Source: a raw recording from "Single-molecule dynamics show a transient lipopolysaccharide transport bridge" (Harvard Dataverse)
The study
The authors label one Lpt subunit at a time (LptA, B, C, D or E) in bacteria, inferred to be live Escherichia coli, and film single molecules by TIRF, which lights only the cell side next to the coverslip. These proteins carry LPS from the inner to the outer membrane. Some strains are perturbed, each with controls.

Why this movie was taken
It is one of many recordings for measuring spot motion with LptC(G153R) induced or not. Grey is labelled LptB, the cytoplasmic ATPase of the inner-membrane complex; the file name suggests a JF dye, but tag and exact dye are unknown. LptC(G153R), a mutant with disrupted binding to LptA, was induced with arabinose (concentration unknown). Nothing is added during filming. Single panel, no cell outlines: 150 frames, 0.10 s apart, 0 to 15.2 s, the start of a 51 s recording. The field is a 30.7 µm spot-rich crop, 0.080 µm per pixel, smoothed and background-subtracted, with fixed contrast and no bleach or drift correction. Brightness and spot counts are not comparable between movies. Spots may vanish by bleaching, blinking or leaving the lit zone; some may be dye on the glass.

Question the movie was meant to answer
How do individual LptB spots move, if at all, when LptC(G153R) is induced?

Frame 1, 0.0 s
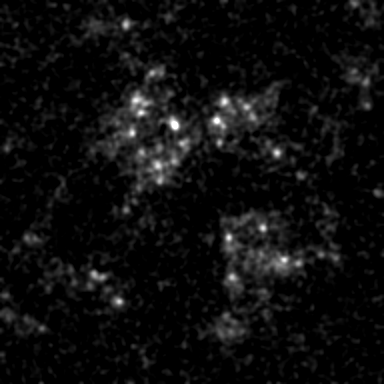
The Lpt machine carries newly made LPS from the inner membrane of *E. coli* across the periplasm to the cell surface. From other work, two LptB ATPases sit on the cytoplasmic face of LptFG and power LPS extraction, while LptC passes LPS to a periplasmic bridge of LptA that docks on LptD/E in the outer membrane. An LptB in a complete bridge is thus indirectly tied to the outer membrane, whose proteins barely move, whereas an LptB in an unbridged complex should diffuse in the inner membrane, and one free in the cytoplasm should move too fast to form a sharp spot. LptC(G153R) binds LptA poorly, so inducing it should test whether bridging holds LptB still; whether normal LptC is also present is not stated.

At the start, LptB molecules appear as roughly two dozen compact spots, concentrated in several hazy patches that are probably cells or groups of cells. The sharpest spots probably moved little during the exposure, which fits membrane-bound complexes or dye on the glass. The haze may include fast-moving or out-of-focus LptB, unresolved molecules, or autofluorescence. The brightest spots could hold more than one labelled LptB. One frame cannot separate tethered from diffusing complexes; the following frames must show that.

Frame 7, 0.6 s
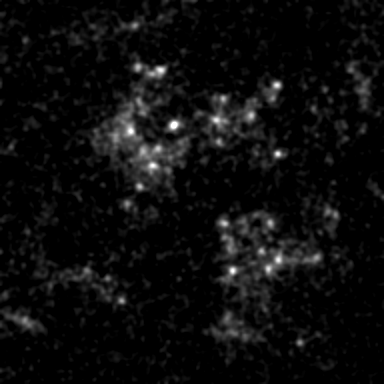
LptB already shows mixed behaviour: a few molecules hold their place for 0.6 s, while others shift or are lost from their spots within a few frames. The brightest spot, between the two upper patches, stays put in every frame, as does an isolated one below the right-hand patch, although its brightness varies. Either could be LptB in a complex still anchored through a bridge, but dye stuck to glass would look the same.

In the lower patch, one spot appears to creep about half a micrometre, roughly what slow diffusion of a large inner-membrane complex could produce, though a swap between neighbouring molecules is possible. A spot near the far end of the upper right patch appears by about 0.2–0.3 s and persists, while one in the upper left patch dims after 0.4 s; movement, blinking or, for the loss, bleaching could explain these. The mixture fits some LptB being unbridged, but without the uninduced control it cannot be credited to LptC(G153R).

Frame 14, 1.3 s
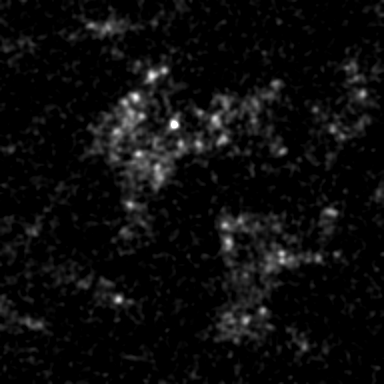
LptB still divides into longer-lasting molecules that shift little and others that appear only briefly. Shifting little is not proof of a tether: inner-membrane proteins commonly diffuse at about 0.01–0.1 µm²/s [PMC3485324], which is only about 0.2–0.5 µm in this 0.7 s. The brightest LptB has not moved over 1.3 s and is the firmest candidate for a held complex. The isolated one below the right-hand patch dims at 0.7 s, then is bright again at the same site from 0.9 to 1.2 s, which fits a blinking dye on slow or immobile LptB, or on glass. By 1.3 s it is dim and perhaps a few tenths of a micrometre away, too uncertain to call release.

Low in the upper left patch, another LptB holds still until 1.0 s and is gone by 1.1 s. The spot then bright about 1.6 µm away was already faintly lit from 0.6 s, so it is a different molecule brightening, not a jump. The loss could be bleaching, blinking or faster motion. In the right-hand patch, a persistent spot stretches and changes shape, suggesting local diffusion or overlapping neighbours.

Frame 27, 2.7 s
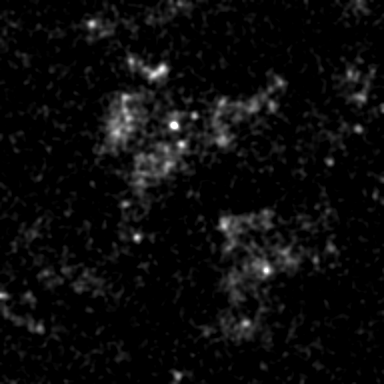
LptB now shows both confinement and probable slow movement. The brightest molecule still holds its site at 2.7 s. In the lower cell patch, another LptB stays at one site from about 1.7 to 2.7 s. Just below the brightest spot, one signal is clear at 1.7 and 2.0 s, nearly lost at 2.2 s and back within about 0.3 µm at 2.4 s. That fits blinking of a confined molecule, though replacement is possible. These could be LptB held by intact bridges, but dye on the glass remains an alternative.

The isolated molecule toward the lower left instead shifts about 0.9 µm between 1.3 and 2.2 s, then is lost by 2.4 s. The brightest spot does not shift with it, so stage drift cannot explain this. If it is one molecule, the pace suits slow inner-membrane diffusion, as expected for an unbridged complex. Its loss could be bleaching, blinking or faster movement. One such track cannot show that LptC(G153R) released it.

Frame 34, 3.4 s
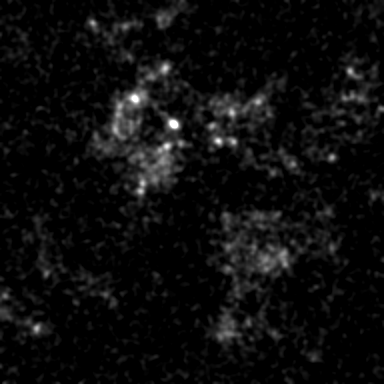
LptB shows one clear slow mover between 2.7 and 3.4 s, while most other changes are dyes appearing or dimming in place. On the outer side of the upper left patch, one LptB slides steadily in one direction, about 0.7–0.8 µm in 0.7 s, while the brightest molecule stays fixed. That pace suits slow inner-membrane diffusion of an unbridged complex. Between it and a neighbour, a bright LptB sharpens from 3.0 s and then holds; all three are visible together at 3.0 s, so it lit up there rather than travelling in.

At the near edge of the upper right patch, two neighbours about 1.2 µm apart keep their sites from 2.9 to 3.4 s while their brightness changes independently, as separate slow or held complexes with blinking dyes would. Below the brightest molecule, the earlier LptB dims in place, and another signal appears about 1.2 µm away while it remains, so this is not a hop. The LptB seen in the lower patch since 1.7 s fades into the haze after about 3.1 s, probably by bleaching or blinking. Bridging could explain the stillest molecules, even with LptC(G153R) induced, but so could dye on glass.

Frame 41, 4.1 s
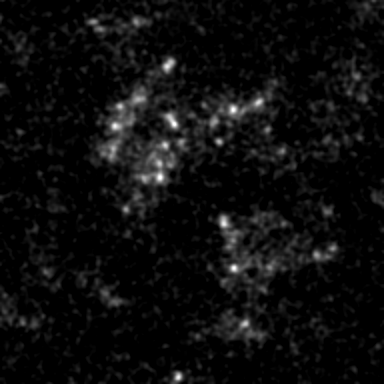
LptB mostly keeps near its sites, but several long-held signals dim or disappear without visibly moving away. The brightest one weakens at its old site from about 3.6–3.7 s, leaving a close pair roughly 0.5 µm apart. The partner shows as a shoulder by 3.5 s while the original remains, so this is not one molecule stepping sideways. A second LptB may have diffused in, or its dye may have switched on; the dimming fits bleaching or blinking, perhaps of one dye among several.

The bright LptB in the upper left patch fades in place by 4.1 s, while one of the two neighbours beside the upper right patch is lost by 4.0 s. In the lower patch, another LptB appears at 3.5 s and creeps about 0.4 µm through 4.1 s, mostly in one direction, as a complex diffusing slowly in the inner membrane would. Below the original bright site, a molecule seen from 3.9 s persists weakly when another appears about 1.2 µm away, again ruling out a simple hop. Small shifts therefore prevail with LptC(G153R) induced, but half a second is too short to tell a bridged complex from a slowly diffusing one.

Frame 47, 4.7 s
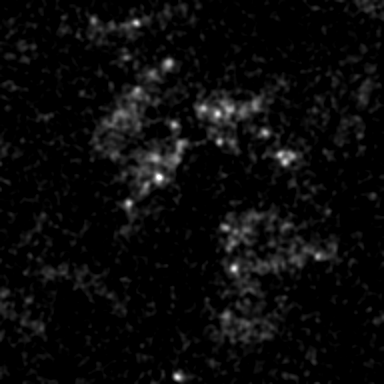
LptB still shows mainly confined complexes, with one better candidate for slow movement. At the lower tip of the central patch, one molecule shifts about half a micrometre by 4.4 s, then stays nearby to 4.7 s, while a brighter neighbour keeps its site throughout. Stage drift cannot explain that difference; slow diffusion of an unbridged complex, or replacement by a neighbour, could.

The remaining spot of the earlier close pair almost vanishes at 4.2 s and is back at the same site from 4.3 s, as expected for a blinking dye on immobile LptB or on glass. Beyond the upper right patch, a spot that brightens at 4.2 s stays within about 0.3 µm through 4.7 s. Nearer that patch, a bright signal appears at 4.6 s about 1 µm from a weaker one that persists, so it is not a hop.

The upper left patch loses most sharp spots after 4.4 s but keeps its haze, fitting bleaching, blinking or faster motion. These mixed behaviours still cannot be assigned to LptC(G153R).

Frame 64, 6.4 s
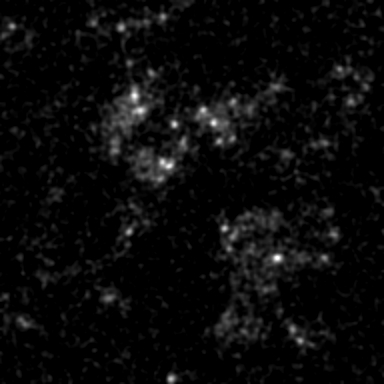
LptB now shows clear slow travel alongside one site that does not move. In a rod-shaped cell beyond the upper left patch, at the edge of the field, one LptB slides along the cell's long axis by about 1.2 µm between 4.7 and 6.4 s, visible in nearly every frame, while another near the end of the same cell stays put. That pace suits slow diffusion in the inner membrane, as expected for an unbridged complex or one on a loose tether. The LptB beyond the lower tip of the central patch creeps roughly half a micrometre by 5.8 s and is lost by 6.1 s, and a signal at the far edge of the lower right patch shifts similarly over 1.7 s.

The spot left from the earlier close pair stays within about 0.1 µm, so stage drift cannot explain these movements; it could be LptB in a bridged complex or dye on the glass. In the lower right patch, a bright signal is lost by 4.8–5.0 s and returns at its old site by about 5.6 s, fitting blinking of LptB that hardly moves. Replacement by neighbours could still mimic the shorter shifts. Whether LptC(G153R) freed the travelling molecules needs the uninduced control.

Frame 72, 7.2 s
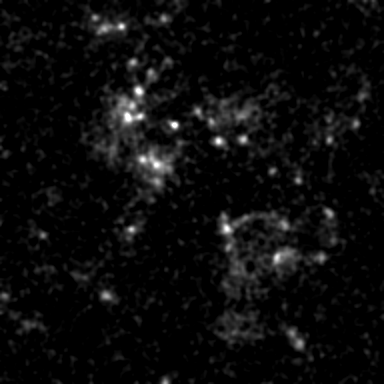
Most LptB keeps to its sites, while one molecule gives a clearer example of movement beside a fixed neighbour. At the near edge of the upper right patch, two spots start about 1 µm apart. One stays within about 0.15 µm to 7.2 s, while the other moves away from it, slowly to 6.9 s and then by about 0.6 µm by 7.1 s, widening the gap to nearly 2 µm. Stage drift cannot do this. An unbridged complex diffusing in the inner membrane could, although the last step might be a swap between molecules.

The remaining spot of the earlier close pair is still fixed. At the upper corner of the lower right patch, LptB is lost into the haze at 6.5 s and returns within about 0.2 µm by 6.9 s, fitting a blinking dye on a confined molecule. In the upper right patch, another dims in place after 6.7 s, probably by bleaching or blinking. Mobile and confined LptB therefore seem to coexist with LptC(G153R) induced, but how much the mutant shifts that balance needs the uninduced control.

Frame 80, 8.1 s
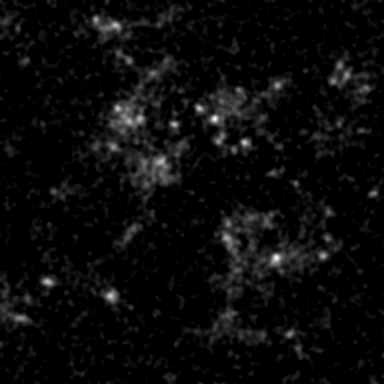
LptB slides along the near edge of the lower right patch, while the molecule that moved before 7.2 s has stopped travelling. At that patch's upper corner, one signal stretches and is resolved by 7.8–7.9 s into two about 0.9 µm apart. The leading one moves steadily along the edge, about 0.7 µm by 8.1 s, and dims; the other stays within about 0.2 µm. Slow diffusion of an unbridged complex along the side of a cell fits, although overlapping flickering neighbours could mimic part of it.

The pair at the near edge of the upper right patch keeps a gap of about 2 µm. The member that had moved stays within about 0.3 µm. The other falls to about half its brightness at 7.5 s but keeps its site, and at 8.0 s a second signal lights up about 0.4 µm from it. The earlier step may have been a brief excursion, or a swap between molecules.

The LptB left from the old close pair flares briefly and by 7.3 s is back at its earlier brightness without shifting, a dye flicker rather than a lasting loss. An isolated LptB toward the lower left creeps about 0.4 µm, compatible with slow inner-membrane diffusion, though its weak middle frames make the path uncertain.

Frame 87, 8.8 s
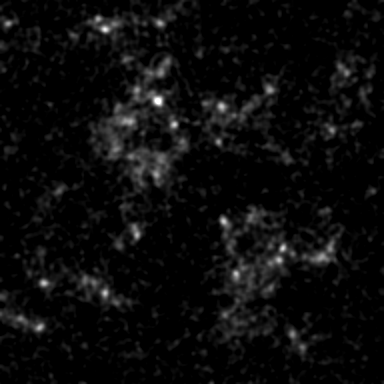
Most LptB again shifts only a few tenths of a micrometre or less, and most new or brightening signals arise in place rather than arriving by visible travel. On the inner side of the upper left patch, one LptB brightens from 8.3 to 8.6 s and stays within about 0.3 µm to 8.8 s. Nearby, the survivor of the first close pair dims at 8.3 s and recovers at its old site. Both fit fluctuating dyes on held or slow complexes; slow diffusion could hide within half a second, and dye on glass remains possible.

In the pair that widened earlier, the LptB that had moved fades by 8.3 s. Its partner's site brightens at 8.2 s and is still lit at 8.8 s, while a close second signal separates from it by about 0.7 µm at 8.5 s and is then lost. Both main sites were already occupied, so the fading is bleaching or blinking, not a hop.

Toward the lower left, the larger of two isolated signals ends about 0.5 µm away. This fits slow inner-membrane diffusion, but a smeared chain of signal at 8.6 s makes exchange possible. LptC(G153R)'s effect is still untested here.

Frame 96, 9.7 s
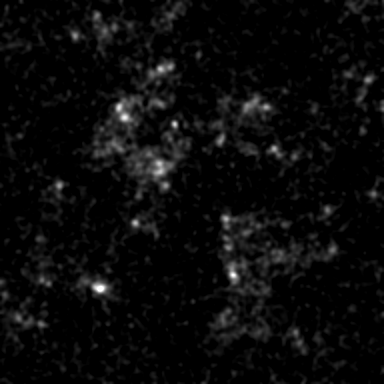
LptB keeps showing slowly moving behaviour beside sites that stay fixed. On the outer side of the upper left patch, one LptB sharpens by 9.0 s and drifts about 0.3 µm. A partner glimpsed at 8.9–9.0 s is resolved from it at 9.3 s about 0.6 µm away, and their gap widens steadily to about 0.9 µm by 9.7 s. The survivor of the first close pair stays fixed, ruling out stage drift. Slow diffusion of an unbridged complex could do this, although overlapping flickering neighbours could mimic it.

Toward the lower left, one LptB shifts about half a micrometre and brightens sharply at 9.3 s, so a second labelled LptB may have lit up or arrived there. In the lower right patch, a bright signal at 9.0–9.1 s fades in place, fitting bleaching or blinking, and another near the opposite edge lights up and is bright from 9.4 s. At the far edge of the upper right patch, a spot is replaced between 9.2 and 9.3 s by one about 1.5 µm away, an exchange, since that is too far in 0.1 s for so large a membrane complex.

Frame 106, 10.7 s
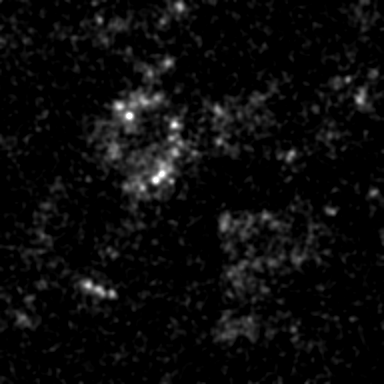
LptB gives its clearest travelling molecule so far, near the outer side of the upper right patch. From 9.7 to 10.4 s one signal moves outward in small successive steps, about 1.1–1.2 µm in 0.7 s, and closes on a neighbour that keeps its site and flickers. The mover is seen in every frame, including those in which both are visible, so a handover to that neighbour cannot explain the path; after 10.5 s the two overlap. Steps of roughly 0.1–0.3 µm per 0.1 s suit an inner-membrane complex diffusing without a bridge, though flickering molecules spaced along the path remain a remote alternative.

The bright signal toward the lower left now proves to be several molecules. From 10.2 to 10.7 s it is resolved into three spots about 1 µm apart in a line, probably along one cell, with the middle one near the 9.7 s site. Neighbours taking turns to light up could therefore explain some earlier shifts there.

At the lower tip of the central patch, two spots 0.6–0.7 µm apart and a weaker neighbour hold within about 0.2 µm from 10.5 to 10.7 s, and the first pair's survivor is still fixed. The lower right patch's sharp LptB is lost by 9.9 s, by bleaching, blinking or faster motion. LptC(G153R)'s contribution remains unresolved.

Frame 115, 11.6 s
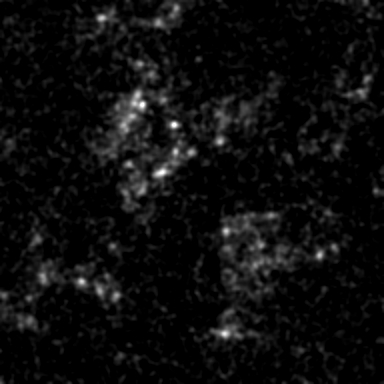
LptB now picks out the border of the central patch. From 10.7 to 11.4 s several signals line up in a curve from below the first pair's survivor toward the patch's lower tip, where they brighten and dim at different times. They probably lie along the side of one or two cells, as labelled complexes in the inner membrane would. Most of the other change is brightening and fading in place. In the pair at the near edge of the upper right patch, one fades after 11.2 s. Its partner, weak at 10.7 s, brightens at 11.2–11.4 s and then dims within about 0.3 µm of the same site. Both are visible at 11.2 s, so this is not a hop. In the upper left patch, the brightest LptB holds until about 11.4 s and then fades, probably by bleaching or blinking, while a neighbour 1.2–1.6 µm away persists.

Toward the lower left, the outer two of the three molecules in line appear to separate from about 2 to 3 µm. At 10.9–11.1 s, however, the old end signal and a new one about 0.5 µm beyond it are visible together, so most of the widening is a neighbour lighting up as the other fades. Release by LptC(G153R) is still unproven.

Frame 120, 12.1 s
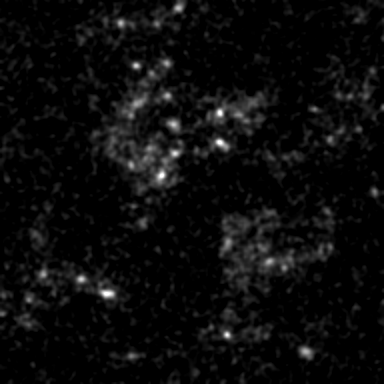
Most LptB shifts little, but toward the lower left two molecules approach each other. About 1.2 µm apart at 11.7 s, they close step by step, through about 0.9 µm at 11.9 s and 0.5 µm at 12.0 s, and merge by 12.1 s into one elongated bright signal, beside a fixed neighbour. Two complexes diffusing along the same cell membrane fit this gradual approach best, though new molecules lighting up between them remain possible.

At the near edge of the upper right patch, one LptB brightens from 11.7 s and stays within about 0.2 µm, while another lights up about 2.3 µm away while the first remains, so this is not a hop. At the lower tip of the central patch, LptB dims at 11.9 s and recovers at the same site by 12.0 s, fitting a blinking dye. At the near edge of the lower right patch, signal moves about 1 µm along the edge to a place where a weaker signal was already lit at 11.7 s, so handover is as likely as sliding.

A spot brightens by 11.8 s beyond the lower right patch and stays within about 0.3 µm. Spots have appeared repeatedly along the same short line there, so it probably lies on a dim rod-shaped cell rather than on bare glass.

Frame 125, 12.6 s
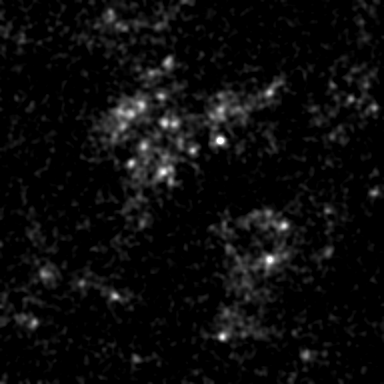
Most LptB still shifts little, and the sharper spots of this half second come mainly from dyes brightening in place, with three signs of slow movement. At the lower end of the lower right patch, one LptB creeps about 0.4 µm in one direction, while brighter LptB higher in that patch holds within 0.2 µm. Beyond the same patch, the spot on the dim rod moves about 0.4 µm along the rod by 12.4 s and then stays there. Toward the lower left, the elongated signal shifts outward about 0.7 µm while dimming, which loss of one of two overlapping molecules would mimic. The first two suit slow diffusion of unbridged or loosely tethered complexes and exclude stage drift, though each is only a little larger than position jitter.

Between the two upper patches, a second signal resolves about 0.8 µm from LptB that has not moved, so this is not a hop; a dim neighbour probably lit up. In the central patch, an LptB at the lower left edge almost vanishes at 12.4 s and returns to the same site at 12.5 s, as a blinking dye on a slow or held complex would.

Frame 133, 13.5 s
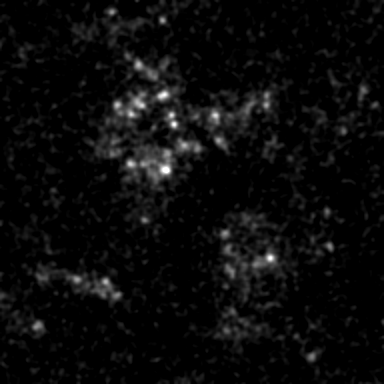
LptB now gives a convincing moving molecule right beside a fixed one. In the pair between the two upper patches, one LptB stays within about 0.15 µm while the other, visible in every frame and similarly bright throughout, swings round it: about 0.45 µm by 13.0 s and about 0.45 µm more between 13.2 and 13.4 s, ending roughly 0.8–0.9 µm from its start. Intermediate positions appear at each stage, and its neighbour does not shift, so neither stage drift nor a single swap explains the path. Slow inner-membrane diffusion of an unbridged complex fits, perhaps round the pole or side of a cell.

Most other traceable LptB shifts by no more than about 0.2 µm. The bright LptB at the near edge of the upper right patch dims in place by 13.0 s, fitting bleaching or blinking. The lower right patch's bright LptB dims at 13.1 s, then recovers at its site. The spot beyond that patch returns after a gap about half a micrometre farther along the same rod; it may have moved, or a new molecule may have lit up. Crediting LptC(G153R) still needs the uninduced control.

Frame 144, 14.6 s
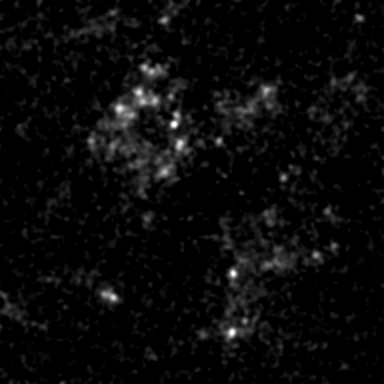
LptB now moves slowly at several places at once, although many molecules still shift little. In the upper left patch, one brightens at 13.7 s and shifts roughly 0.7 µm in one direction by 14.4 s through intermediate positions. At the lower end of the lower right patch, LptB brightens at 13.6 s and creeps steadily about 0.4 µm by 14.3 s, then pauses to 14.6 s. On the near edge of that patch, another appears at 13.7 s and slides about 0.55 µm by 14.6 s, brightening as it goes. The fixed member of the pair between the two upper patches stays put, so drift cannot explain any of these. Slow inner-membrane diffusion of unbridged or loosely tethered complexes fits, though overlapping neighbours could mimic parts, notably in the upper left patch, where the signal is elongated at 13.9 s. The pair's other member shifts back and forth within about 0.6 µm of its 13.5 s site.

Two LptB molecules inside the upper right patch, about 1.2 µm apart, hold from 14.0 to 14.4 s and are lost by 14.6 s, while the central patch's brightest LptB fades in place; bleaching or blinking fits both. Still and moving LptB thus coexist with LptC(G153R) induced.

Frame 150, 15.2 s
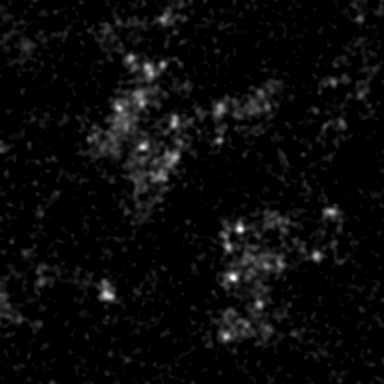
LptB keeps wandering slowly at two places in the lower right patch. At its lower end, the molecule that crept earlier turns back: after 14.9 s it moves the opposite way and ends about 0.55 µm from its 14.6 s site by 15.2 s, dimming as it goes. On the near edge, the LptB that was sliding continues about 0.3 µm in the same direction. LptB at the far edge of that patch and the fixed member of the pair between the upper patches do not shift, so drift cannot explain either. A back-and-forth path is what slow diffusion in the inner membrane, or a loose tether, should give, though an overlapping neighbour could mimic part of it.

Inside the upper left patch, another LptB emerges by 14.9 s and holds within about 0.2 µm. The signal toward the lower left dims, then recovers nearby at 15.1 s, fitting blinking. A bright spot appears in the lower right patch only at 15.2 s while its neighbours remain, so it is not their hop.

Nearly still sites and slow motion thus coexist to the end of this excerpt; LptC(G153R)'s share needs the uninduced control.

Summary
The Lpt machine moves LPS from the inner membrane to the *E. coli* cell surface. From other work, LptB powers LPS extraction by LptFG, and LptC passes LPS to an LptA bridge docked on LptD/E. A bridged LptB should therefore be held nearly still, while an unbridged one should diffuse in the inner membrane. Over 0–15.2 s, most traceable LptB shifted only 0.1–0.3 µm in half a second, but that is not stillness: followed over 0.1–0.6 s, the signals spread at about 0.03 µm²/s on average, within the 0.01–0.1 µm²/s reported for bacterial inner-membrane proteins [PMC3485324]. Two sites stayed fixed within about 0.1–0.2 µm for nearly the whole excerpt: the brightest, between the upper patches, which dimmed lastingly at 3.6–3.7 s, and one at the near edge of the upper right patch. Beside such fixed sites, individual LptB travelled 0.5–1.3 µm: along a rod-shaped cell at 4.7–6.4 s, along the lower right patch's near edge at 7.2–8.1 and 13.7–15.2 s, near the upper right patch at 9.7–10.4 s, between the upper patches at 12.6–13.4 s and in the upper left patch at 13.7–14.4 s. Many other signals brightened, vanished or returned in place, fitting blinking or bleaching. The balance did not visibly change over time.

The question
The movie answers this partly. With LptC(G153R) induced, most traceable LptB wandered slowly, as complexes diffusing in the inner membrane would, and a few sites stayed fixed. The best single movements are at 4.7–6.4, 9.7–10.4 and 12.6–13.4 s, where the molecule is seen through intermediate positions beside an unmoving neighbour. The movie alone does not show that LptC(G153R) caused this. Two uninduced recordings and three other induced ones, measured the same way, spread at a similar average rate (about 0.03–0.04 µm²/s, with overlapping uncertainty), so no clear effect of induction appears here. That comparison is weak: it uses small spot-rich crops, follows only steps under about 0.3 µm per frame, leaves out the brightest sites and could miss a change in the fraction held still. Nor can it tell bridged LptB from dye on glass. Many full-field tracks sorted into still and moving fractions, plus a glass-background control, would.

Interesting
Two sites are occupied in almost every frame for 15 s. They could be long-lived bridges, clusters of complexes or sticky glass; one dims as if one of several dyes bleached. High confidence in the persistence, low in the cause. Test with labelled LptD and cell-free glass.

Several moving molecules follow rod-shaped outlines, and one in the lower right patch creeps about 0.4 µm and then turns back. This suits diffusion within a narrow cell membrane rather than directed transport. Moderate confidence, because neighbours taking turns to light up can look similar where spots crowd. Test with sparser labelling and tracks mapped onto cell outlines.

The upper left patch kept its haze when sharp spots were lost (4.4–4.7 s). A fast pool of LptB, perhaps unassembled, could hide there and bias tracks toward slow molecules. Low confidence; autofluorescence or out-of-focus LptB would do the same. Test with unlabelled cells, shorter exposures and an LptB mutant that cannot bind LptFG.

